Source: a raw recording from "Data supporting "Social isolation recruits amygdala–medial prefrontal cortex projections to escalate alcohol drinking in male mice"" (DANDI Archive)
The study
The authors image amygdala or medial prefrontal neurons in male mice before or during social isolation, to ask how isolation and the amygdala-prefrontal pathway affect alcohol drinking and neural responses to alcohol and social contact.

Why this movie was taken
It is one of many resident-intruder recordings, compared before and after 14 days of isolation, with and without stimulation. Mouse M2-3, before isolation, moves freely in its home cage with an unfamiliar juvenile, added roughly 40 s before the clip. Red light (20 Hz) stimulates Chrimson-expressing amygdala axon terminals in this cortex; the clip lies within the 5-min stimulation period. Prelimbic neurons express GCaMP7f (brighter when active), imaged by one-photon miniscope through a GRIN lens. Left: background-filtered fluorescence. Right: rise above each pixel's 25th percentile in this clip, a difference and not dF/F. 200 frames, 0 to 59.7 s, about 0.3 s apart, each averaging 3 raw frames, so individual light pulses are not resolved. No motion or bleaching correction was applied. Scale not recorded; the picture may be rotated or mirrored. Social contact times are not stored, behaviour is not shown, and the clip has no pre-juvenile baseline.

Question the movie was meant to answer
How, if at all, does prelimbic activity vary across the field and over time during a juvenile encounter with amygdala terminal stimulation, before isolation?

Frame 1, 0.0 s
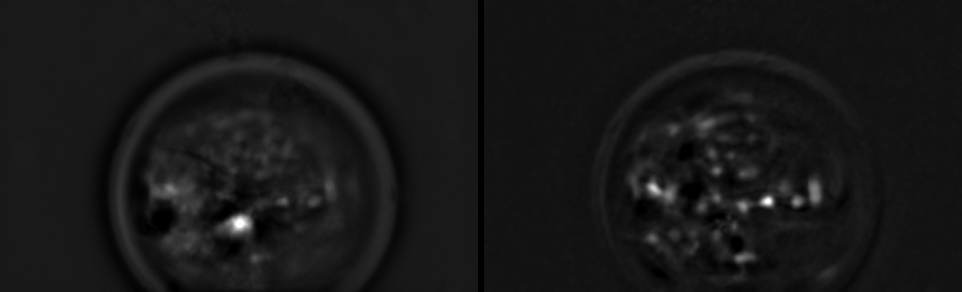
Prelimbic cortex, part of the medial prefrontal cortex, is a mix of excitatory pyramidal neurons and local inhibitory interneurons. Amygdala axons are known from other work to contact both, so driving their terminals can excite some cells directly and suppress others through local inhibition. Here red light drives Chrimson in those terminals at 20 Hz while a not-yet-isolated mouse shares its cage with a juvenile. GCaMP7f brightens as spiking lets calcium into a neuron and fades over a second or so, so it reports bursts of firing rather than single spikes or light pulses. The question is which neurons change, and when.

At the start, activity is already uneven. A scattered subset of cell-sized spots stands above its own low level for this minute, most strongly in a row running from mid-field to the lens edge and in a cluster near the opposite edge, while many neighbours sit near theirs. The brightest body in the filtered view shows little rise, so it is probably a strongly labelled cell or steady fluorescence rather than a neuron now firing more. The lens rim also shows in the difference view, so tissue shift may contribute to some spots. Stimulation and the juvenile are both present already, so neither can yet be credited.

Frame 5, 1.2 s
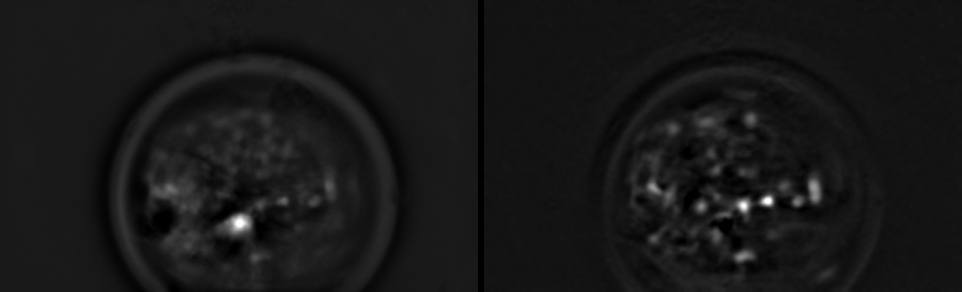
Individual prelimbic neurons are changing activity independently rather than the field rising together. The neuron at the mid-field end of the bright row climbs over about 0.9 s, and a cell in the upper field, barely above its low level at first, brightens by 0.6 s and holds. Much of this rise falls between 0.3 and 0.9 s, when the lens rim is nearly still, so calcium entry from renewed spiking is more likely than tissue shift. The next cell along the row stays high, consistent with continued firing, while the cluster near the opposite edge dims somewhat, as GCaMP7f would if its firing eased.

At 1.2 s the rim fringe returns and the field turns mottled, so the cluster's last drop may be partly movement. A shared 20 Hz drive could produce such mixed responses if amygdala input or local inhibition differs between cells, but social or spontaneous activity would look the same here.

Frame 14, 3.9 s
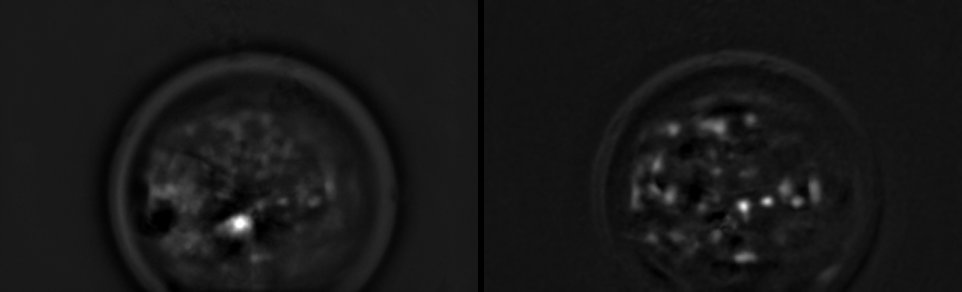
Prelimbic activity is being redistributed gradually among cells, with no shared surge or shutdown. Between 1.8 and 3.6 s, while the lens rim stays mostly quiet, the second neuron of the bright row fades steadily, as do a dimmer cell just beyond the row's mid-field end and a small cell above it. The mid-field end neuron holds its level longer. In mouse cerebellar slices jGCaMP7f loses half its signal about 0.13 s after ten spikes (PMC12045362), far faster than these declines, so either the cells taper their firing or they clear a large calcium load slowly. The fluorescence alone cannot separate the two.

In the cluster near the opposite edge, the brightest spot keeps fading while its neighbour brightens, which suggests separate cells rather than one common drop. A cell in the upper field also rises modestly. The mottling at 1.2 s cleared as the rim settled, supporting movement as its cause; the rim fringe returns at 3.9 s, so the last small differences are less secure. Stimulation was on throughout, so differing local inhibition, adaptation or social input could each explain this mix.

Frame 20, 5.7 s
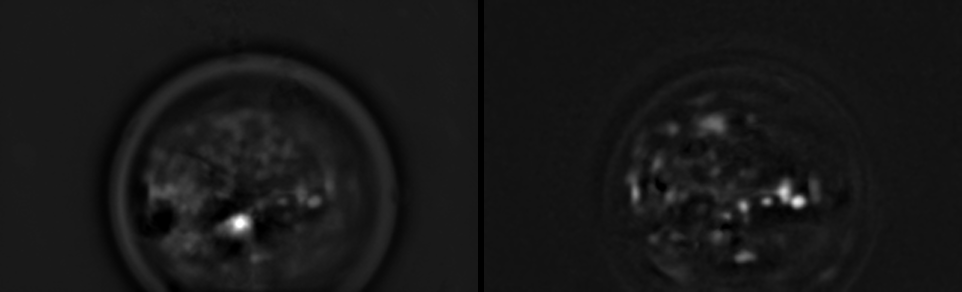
Two neighbouring prelimbic neurons near the lens-edge end of the bright row become strongly active while the cells further along the row wind down. The upper one is already rising by 4.5 s; the outer one climbs mostly after 4.8 s and is the brightest rise in the field by 5.7 s. This climb lasts about a second, longer than GCaMP7f needs to report one brief burst, so calcium is probably accumulating over repeated spiking. The staggered rise suggests two cells that perhaps share input, though one-photon blur could mix their signals.

The row's mid-field end neuron now fades along with the second, and several upper-field cells dim slightly. The rim is mostly quiet, so movement is an unlikely cause; the dark band beside the active pair may be a background-filter effect rather than inhibition. Because stimulation continues throughout, its onset cannot explain this timing. Changing local excitation and inhibition, or an unseen social event, could.

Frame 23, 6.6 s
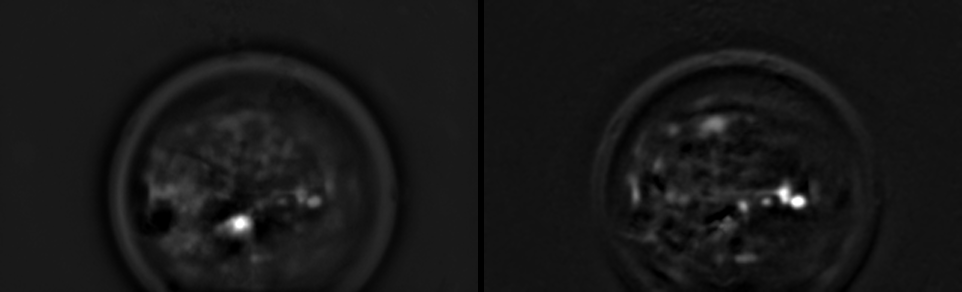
The two active prelimbic neurons near the lens edge are still gaining activity rather than ending a brief burst. In the filtered view, which does not saturate at these cells, the outer cell climbs steadily from 5.7 to 6.6 s and its upper neighbour climbs beside it; the difference view reaches the top of its display range and hides part of this rise. A climb that goes on for this long needs continuing calcium entry, so both cells are probably still firing repeatedly.

The row's mid-field end neuron and a small cell above the row keep fading slightly up to 6.3 s with the rim quiet, so this activity is not spreading along the row. Such local persistence under a shared 20 Hz drive fits unequal amygdala input or recurrent excitation, but also an unseen social event.

At 6.6 s the rim shifts sharply and the lower field turns mottled, so the loss of cells there is probably tissue movement, not silencing.

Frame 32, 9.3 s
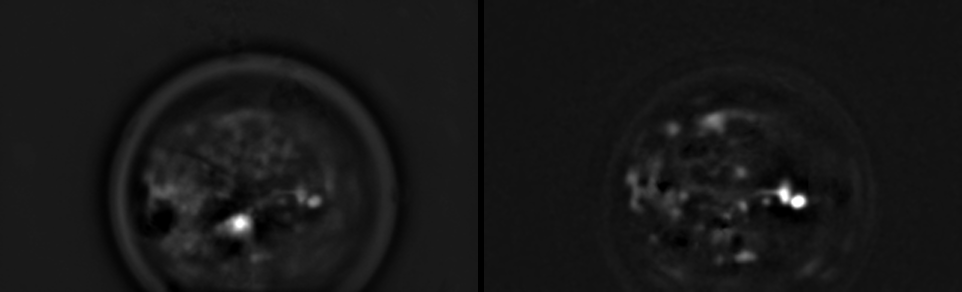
Two prelimbic neurons that were quiet, some distance apart, begin firing more as the strongly active pair near the lens edge reaches its peak. A small cell in the central field above the row emerges between 8.4 and 9.0 s and brightens again by 9.3 s; over the same time, the small cell beside the large upper-field spot strengthens a little. The rim stays quiet, so calcium entry explains these rises better than movement. Their similar timing could reflect a common input, but two cells rising once could also coincide by chance.

In the filtered view both lens-edge cells climb until about 8.1 to 8.4 s, which fits repeated spiking for roughly three to four seconds; the upper cell then starts to fall while the outer one is nearly level. The large upper-field spot brightens until about 8.4 s and then softens slightly, and a cell in the cluster near the opposite edge steps up at 7.8 to 8.4 s. The row's mid-field end neuron and its neighbour keep waning, so the active subset is still changing under constant stimulation. The lower-field cells return by 7.2 s as the rim settles, supporting movement as the cause of most of their loss at 6.6 s.

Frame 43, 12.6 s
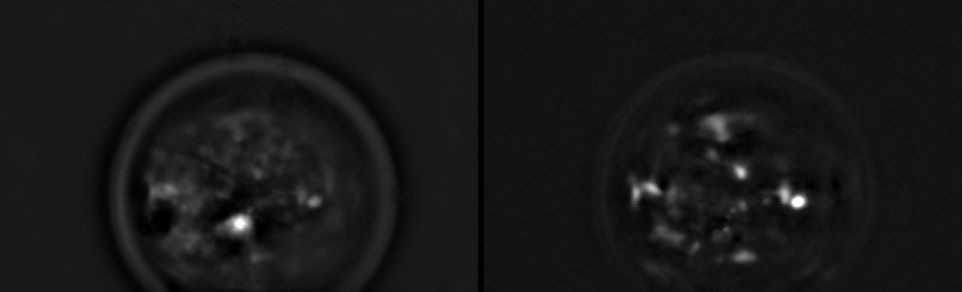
Activity is now recruiting neurons across the field while both cells of the lens-edge pair pass their peak. The small central cell above the row keeps climbing until about 11.7 s and then eases slightly, so it was probably firing repeatedly for about three seconds. A cell in the cluster near the opposite edge rises to a peak at 10.8 s and stays high. By 11.4 s a fainter cell appears between the central cell and the large upper-field spot, which gains a lower lobe, perhaps a neighbouring cell. These rises persist when the rim is quiet at 10.8 and 12.0 s, so movement alone is unlikely.

The small cell beside the large upper spot fades while the central cell climbs, weakening the earlier idea of a common input. In the filtered view the upper lens-edge neuron loses a good part of its rise by 12.6 s, whereas its outer partner declines slowly behind a saturated difference display. Their different rates support two separate cells. Such staggered changes under constant stimulation fit shifting local excitation and inhibition or social input. A diffuse patch toward the cluster in the lower field appears after 11.4 s, but could be out-of-focus activity or a small tissue shift.

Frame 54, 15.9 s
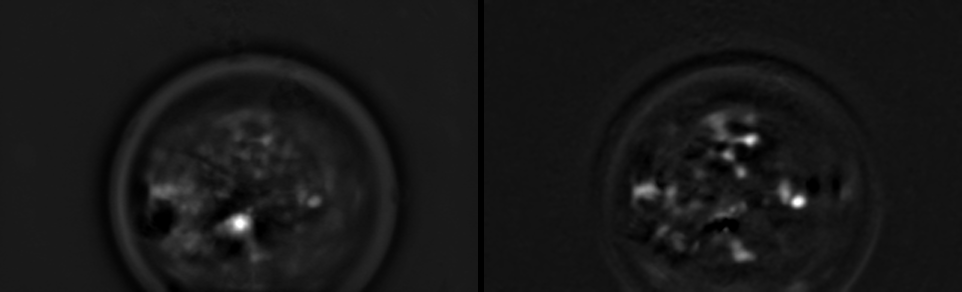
Activity in prelimbic cortex is passing to a different set of upper-field neurons while the small central cell winds down. A cell beside the large upper-field spot climbs from 13.2 to about 14.4 s and then rises slowly, so it is probably firing repeatedly; a fainter neighbour above it also rises by 13.2 s and persists. The central cell dims gradually over the whole interval, as its firing tapers or its calcium clears. The faint cell seen above it at 12.6 s fades, and a separate one just beside that spot brightens by 15.3 s.

The outer lens-edge neuron is still bright about ten seconds after its rise, but the filtered view shows it declining steadily; it has lost roughly a third of its peak rise, so its long bright period is a slow decay and need not mean constant firing. The diffuse patch toward the cluster persists and splits into parts, making slow or out-of-focus activity more likely than a brief tissue shift. A separate spot below the brightest body, active since the start, gains an inner neighbour by about 14.4 s.

Local circuit competition could produce this turnover under constant stimulation, but so could independent social inputs. The rim shifts at 15.9 s, so the weakening of lower-field cells there is less secure.

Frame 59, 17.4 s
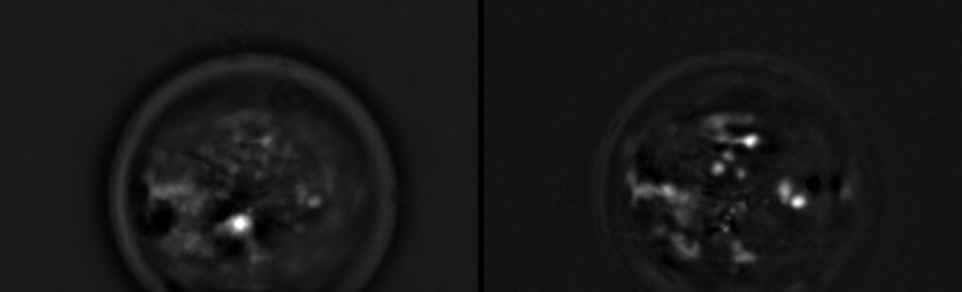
A previously quiet prelimbic neuron in the central upper field switches on, while activity builds in the cluster opposite the lens-edge pair. The new cell, beside the waning small central cell, is absent at 16.5 s, appears at 16.8 s and strengthens to 17.4 s, as a fresh bout of spiking would do. In the cluster, the inner cell climbs steadily, and a diffuse glow develops beside it from 16.8 s, perhaps from dendrites or deeper cells blurred by one-photon imaging. Rim movement comes and goes while these signals keep rising, so it is unlikely to drive them.

The upper lens-edge neuron stops falling for a moment but does not clearly rise again, while its outer partner keeps declining slowly. Lower-field cells near the cluster also strengthen, making their weakness at 15.9 s likely movement. Several sites rising together hints at shared amygdala, social or arousal drive, but their different onsets also fit local recruitment. The change around the brightest body at 17.4 s is probably tissue shift.

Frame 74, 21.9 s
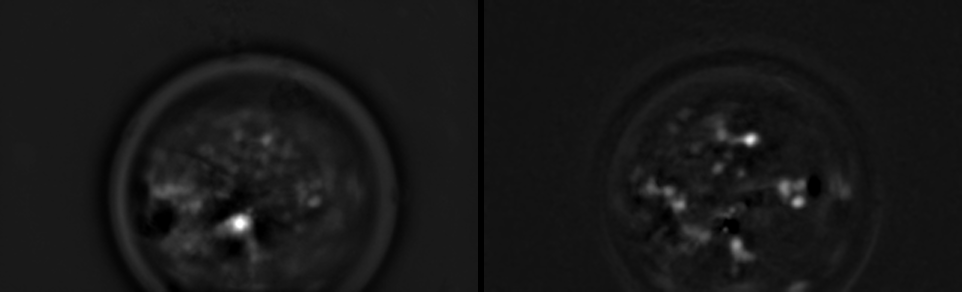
Prelimbic activity is moving between immediate neighbours within two local groups, while one upper-field cell has a second bout. In the cluster opposite the lens-edge pair, the inner cell fades after 18.0 s, while a neighbour further into the field appears by 18.9 s and is a distinct bright spot by 20.4 s. At least part of the glow noted at 17.4 s was therefore probably this cell starting to fire. At the lens-edge pair, a third neuron appears beside the upper cell by 19.8 s and persists, while the outer cell, declining since about 8.4 s, has now faded enough to leave the saturated range.

The bright cell beside the large upper-field spot, level since about 17 s, climbs again from 18.6 to 19.5 s in the filtered view and then falls; the thin streak leading inward from it brightens too, as a dendrite of that cell might. The central cells wane together. The spot below the brightest body weakens as its inner neighbour strengthens, suggesting separate sources.

Local inhibition, adaptation or social input could produce these handovers under constant stimulation. Three separate sites begin rising within about a second near 19 s, but their onsets differ, so this is weak evidence for a common drive. Lower-field changes at 21.9 s accompany a shift around the brightest body, so they may be movement.

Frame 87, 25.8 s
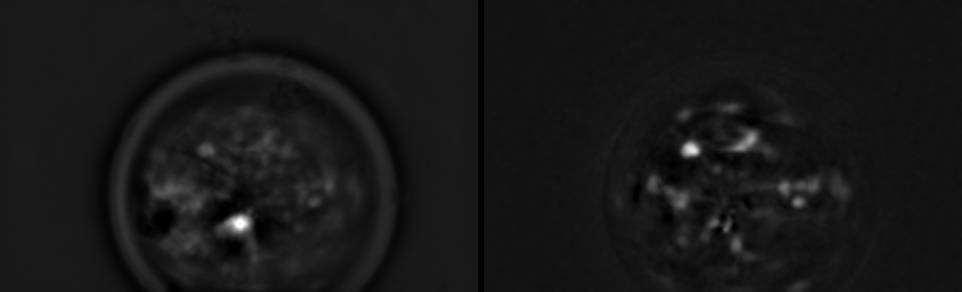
Three previously quiet prelimbic neurons switch on at about the same time, in the upper field and at the lens edge, while older active cells wind down. One, in the upper field on the side toward the cluster, is barely visible at 24.0 s, clear by 24.6 s and the brightest rise in the field by 25.8 s; it also emerges in the filtered view. It climbs for almost two seconds, through both quiet and shifting rim, so calcium is probably accumulating over repeated spiking.

The bright upper-field cell keeps fading while a neighbour just below it rises steadily from about 23.7 s, and the two together form a slanting band. A separate cell with an inward-pointing process is therefore more likely than tissue distortion, although the faint arcs around it could still be optical.

The dark oval beside the lens-edge group fills by 24.0 s and brightens over about two seconds. It is the outermost neuron of the row, active at the start and at its lowest level until now, so the filling is renewed activity there. The original pair, the small central cells and the spot below the brightest body mostly weaken. These onsets lie within about two seconds of each other, which a common input could explain, but so could local circuit turnover or chance.

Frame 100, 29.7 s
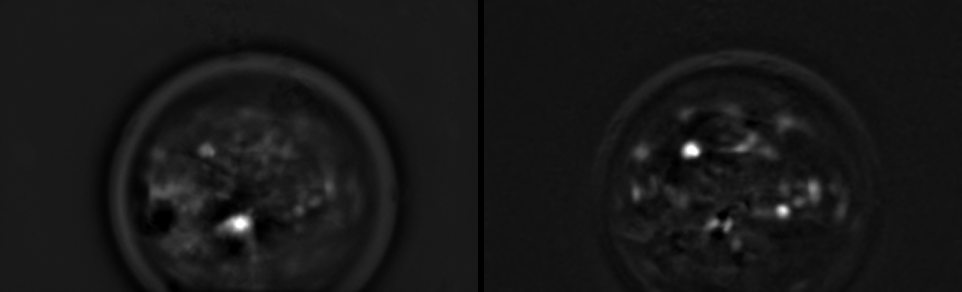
A second, distant prelimbic neuron now switches on while the upper-field cell that rose at 24 s reaches its peak. The new cell, beside the bright row on its lower-field side, is faint at 27.0 s, distinct at 27.6 s and bright by 28.5 s, then softens slightly. Its climb takes over a second, so repeated spiking is likely. The upper-field cell brightens until about 27 s; the filtered view shows it then beginning a slow decline that the saturated difference view hides. The gap between onsets argues against one shared trigger under constant stimulation, and fits separate local or social drive.

At the lens edge, the row's outermost neuron keeps brightening until about 27 s and stays high, and a part just below it begins to rise by 29.7 s. Near the opposite lens edge, activity appears to move outward: the cluster's inner cells wane as an outer spot emerges from 27.6 s. Another there and one in the upper field appear by 29.1 s, but the rim shifts at 29.7 s, leaving their strength uncertain. The slanting band persists through quiet rim and fades slowly, as expected if it is two neighbouring cells whose activity is waning.

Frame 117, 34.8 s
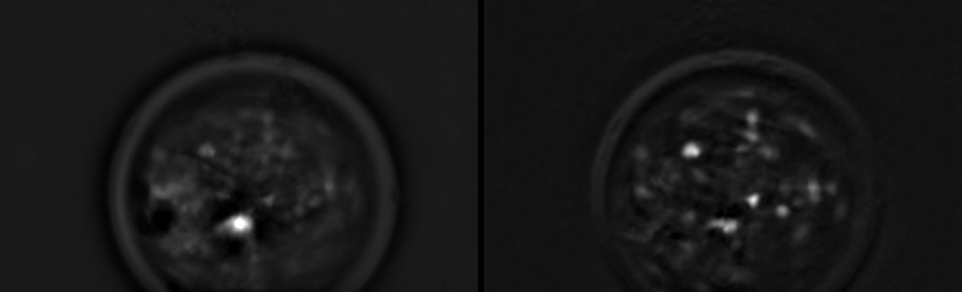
A previously quiet prelimbic neuron at mid-field now becomes active while the neuron that switched on below the row at about 27 s winds down. The mid-field cell begins to rise at about 31.5 s, is clear by 32.4 s and is still strengthening at 34.8 s. The largest rim shift so far, from 30.3 to 31.5 s, precedes most of this climb, and the cell keeps rising once the rim is quiet, so spiking is more likely than tissue shift. It sits between the two row cells that were bright at the start, about one cell width from each, while tissue drift is far smaller than that; it is therefore a different neuron from the row-end cell that waned earlier. The cell below the row and the strong upper-field cell both fade throughout, as firing tapers or calcium clears slowly.

The slanting band breaks into separate spots: its upper end strengthens by 33.9 s and another cell above it is clear by 34.8 s, so several neurons contributed. The lower part of the lens-edge neuron's signal rises until about 31 s and then dims. Such opposite changes under constant stimulation still fit shifting local or social input. Changes around the brightest body remain suspect for movement.

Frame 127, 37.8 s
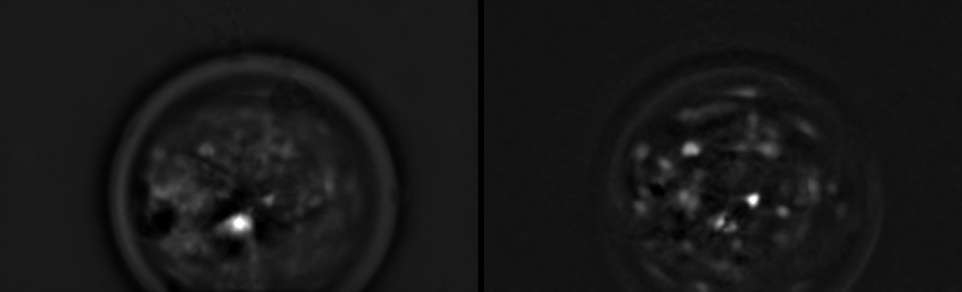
Prelimbic activity is being recruited around the cluster opposite the lens-edge group while the older upper-field cells taper. A small neuron on the cluster's upper-field side emerges from 35.4 s and holds from about 36.3 s. A broader patch further into the field is then faint at 36.3 s and strong by 36.9 s. It stays strong through both quiet and shifting rim, so calcium entry is more likely than movement. Its blurred outline suggests a deeper neuron or overlapping cells and dendrites.

The mid-field neuron climbs further until about 37.2 s in the filtered view, although the difference display is near its limit, so it is probably still firing. The strong upper-field cell dims slowly. The two spots at the slanting band's upper end fade while their lower neighbour persists, supporting separate neurons. Nearby arcs strengthen, so a focus change could also contribute.

This staggered turnover fits local circuit or social drive, with stimulation unchanged. The lens-edge group's drop and the breakup around the brightest body at 37.8 s coincide with a rim shift and are less secure.

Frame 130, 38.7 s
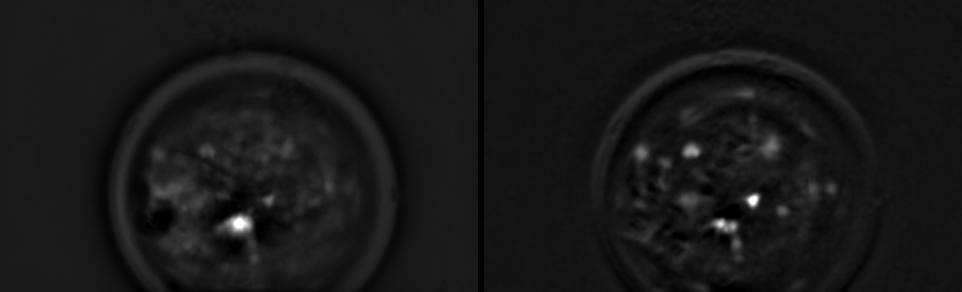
Prelimbic activity mostly persists in its current set of neurons, with modest gains at several sites. A cell on the outer, upper-field side of the cluster strengthens from 37.8 to 38.7 s, although its inner neighbour dims. The mid-field neuron is still climbing slowly in the filtered view, so it is probably still firing; the strong upper-field cell keeps its slow decline.

The streak below the brightest body rises in small steps from 38.1 s, before the larger rim shift at 38.7 s, so it probably includes added calcium entry as well as displacement. A cell near the large upper-field spot rises in the same gradual way. Most other changes track movement. The long upper-field arc largely vanishes at 38.4 s as the rim shifts, too abruptly for many dendrites to fall silent together, so the arcs are more likely optical or focus-related. The paired spots at the brightest body remain suspect for displacement, and the broad patch's softening is also insecure. With stimulation unchanged, nothing here marks a shared response.

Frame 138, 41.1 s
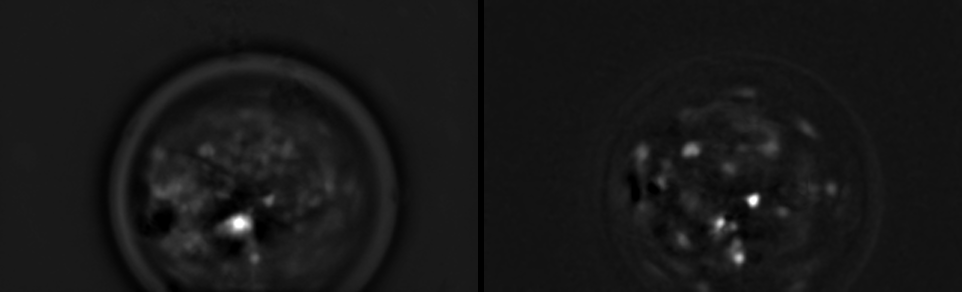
Prelimbic activity is being recruited in the lower field and then in one central cell, while the mid-field neuron stays active. Below the brightest body, the outer end of the streak climbs from faint at 38.7 s to a distinct, cell-sized spot at 41.1 s, and it also emerges in the filtered view. Its inner end does not follow, so the streak probably contains separate sources, one a neuron firing repeatedly. A dimmer lower-field cell toward the cluster appears by 39.6 s and strengthens, and a central cell above the row emerges at 40.8 s. The first two gains span quiet and shifting rim, favouring calcium entry; the central cell is newer and less certain.

The broad patch fades, consistent with waning firing. The paired spots at the brightest body persist after the rim settles, so a brief displacement no longer explains them; lasting displacement, focus change or activity could. The upper arcs return with the quiet rim, supporting an optical origin. These staggered onsets still fit local or social drive under constant stimulation.

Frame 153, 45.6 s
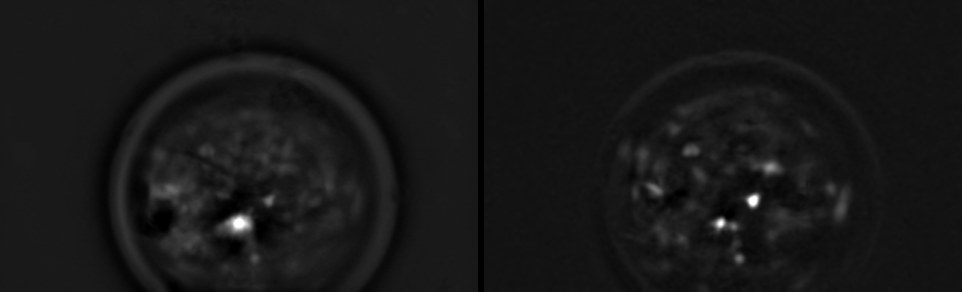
The long-active mid-field neuron lulls and recovers, and a cluster neuron that had been quiet fires again, while the lower-field cells taper. In the filtered view the mid-field neuron loses about a third of its rise by 42.9 s and regains it by 45.6 s, a change hidden by saturation of the difference view. Above the row, a cell just lensward of the small central cell emerges by 42.6 s and strengthens to 45.6 s. At the lens edge, an elongated source grows slowly from about 42 s. The rim is mostly quiet over the later part of these rises, so renewed spiking is likely; the elongated source may be overlapping cells or a blurred dendrite.

Beside the cluster, dark patches give way to a narrow bright streak between 44.4 and 45.6 s. The streak occupies the place and slant of the elongated cell that was bright at the start and near 11 s, and it climbs over about a second while the rim is quiet. It is therefore probably that neuron re-entering the active set from its lowest level, rather than shifted tissue or released inhibition.

The central cell that had just appeared is nearly gone by 44.1 s. The streak's outer neuron below the brightest body fades steadily, and the lower-field cell toward the cluster peaks around 42.6 s before waning. Several cells rise near 45 s, which allows a common input but does not show one.

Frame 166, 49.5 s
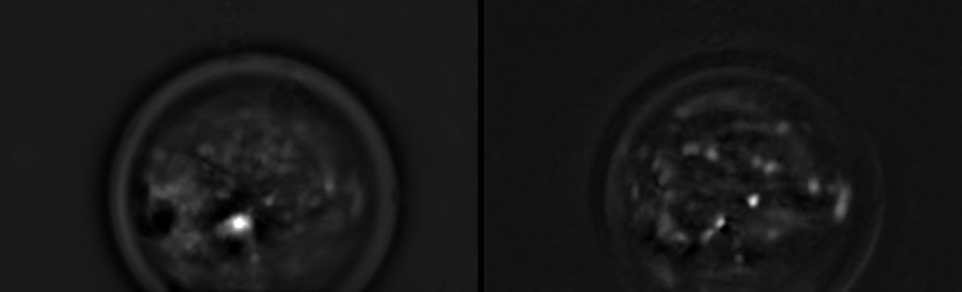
Several separated prelimbic neurons become active within about a second and a half, while the long-active mid-field neuron winds down again. Between 47.4 and 48.9 s, with the rim quiet, a cell appears beside the large upper-field spot, another emerges farther up the field, and one strengthens just inside the elongated lens-edge source. The lens-edge cell also stands out in the filtered view by 49.5 s. Above the row, the recently active cell dims until about 48.0 s and then recovers, with a neighbour joining it by 48.9 s, so it probably resumed firing after a lull.

A shared input, perhaps social or arousal-related, could align these onsets. However, this many cells starting together is no more than independent bouts of the same cells would produce by chance somewhere in the minute, so the episode is weak evidence for coordination. The mid-field neuron declines from about 45.9 s, losing about a third of its level before contact with any recovery, the cluster neuron fades, and the streak's outer neuron keeps fading, so this is not a field-wide rise. A streak below the brightest body begins to rise at about 48.3 s with a quiet rim and sharpens as the rim shifts at 49.5 s, leaving activity and displacement unresolved.

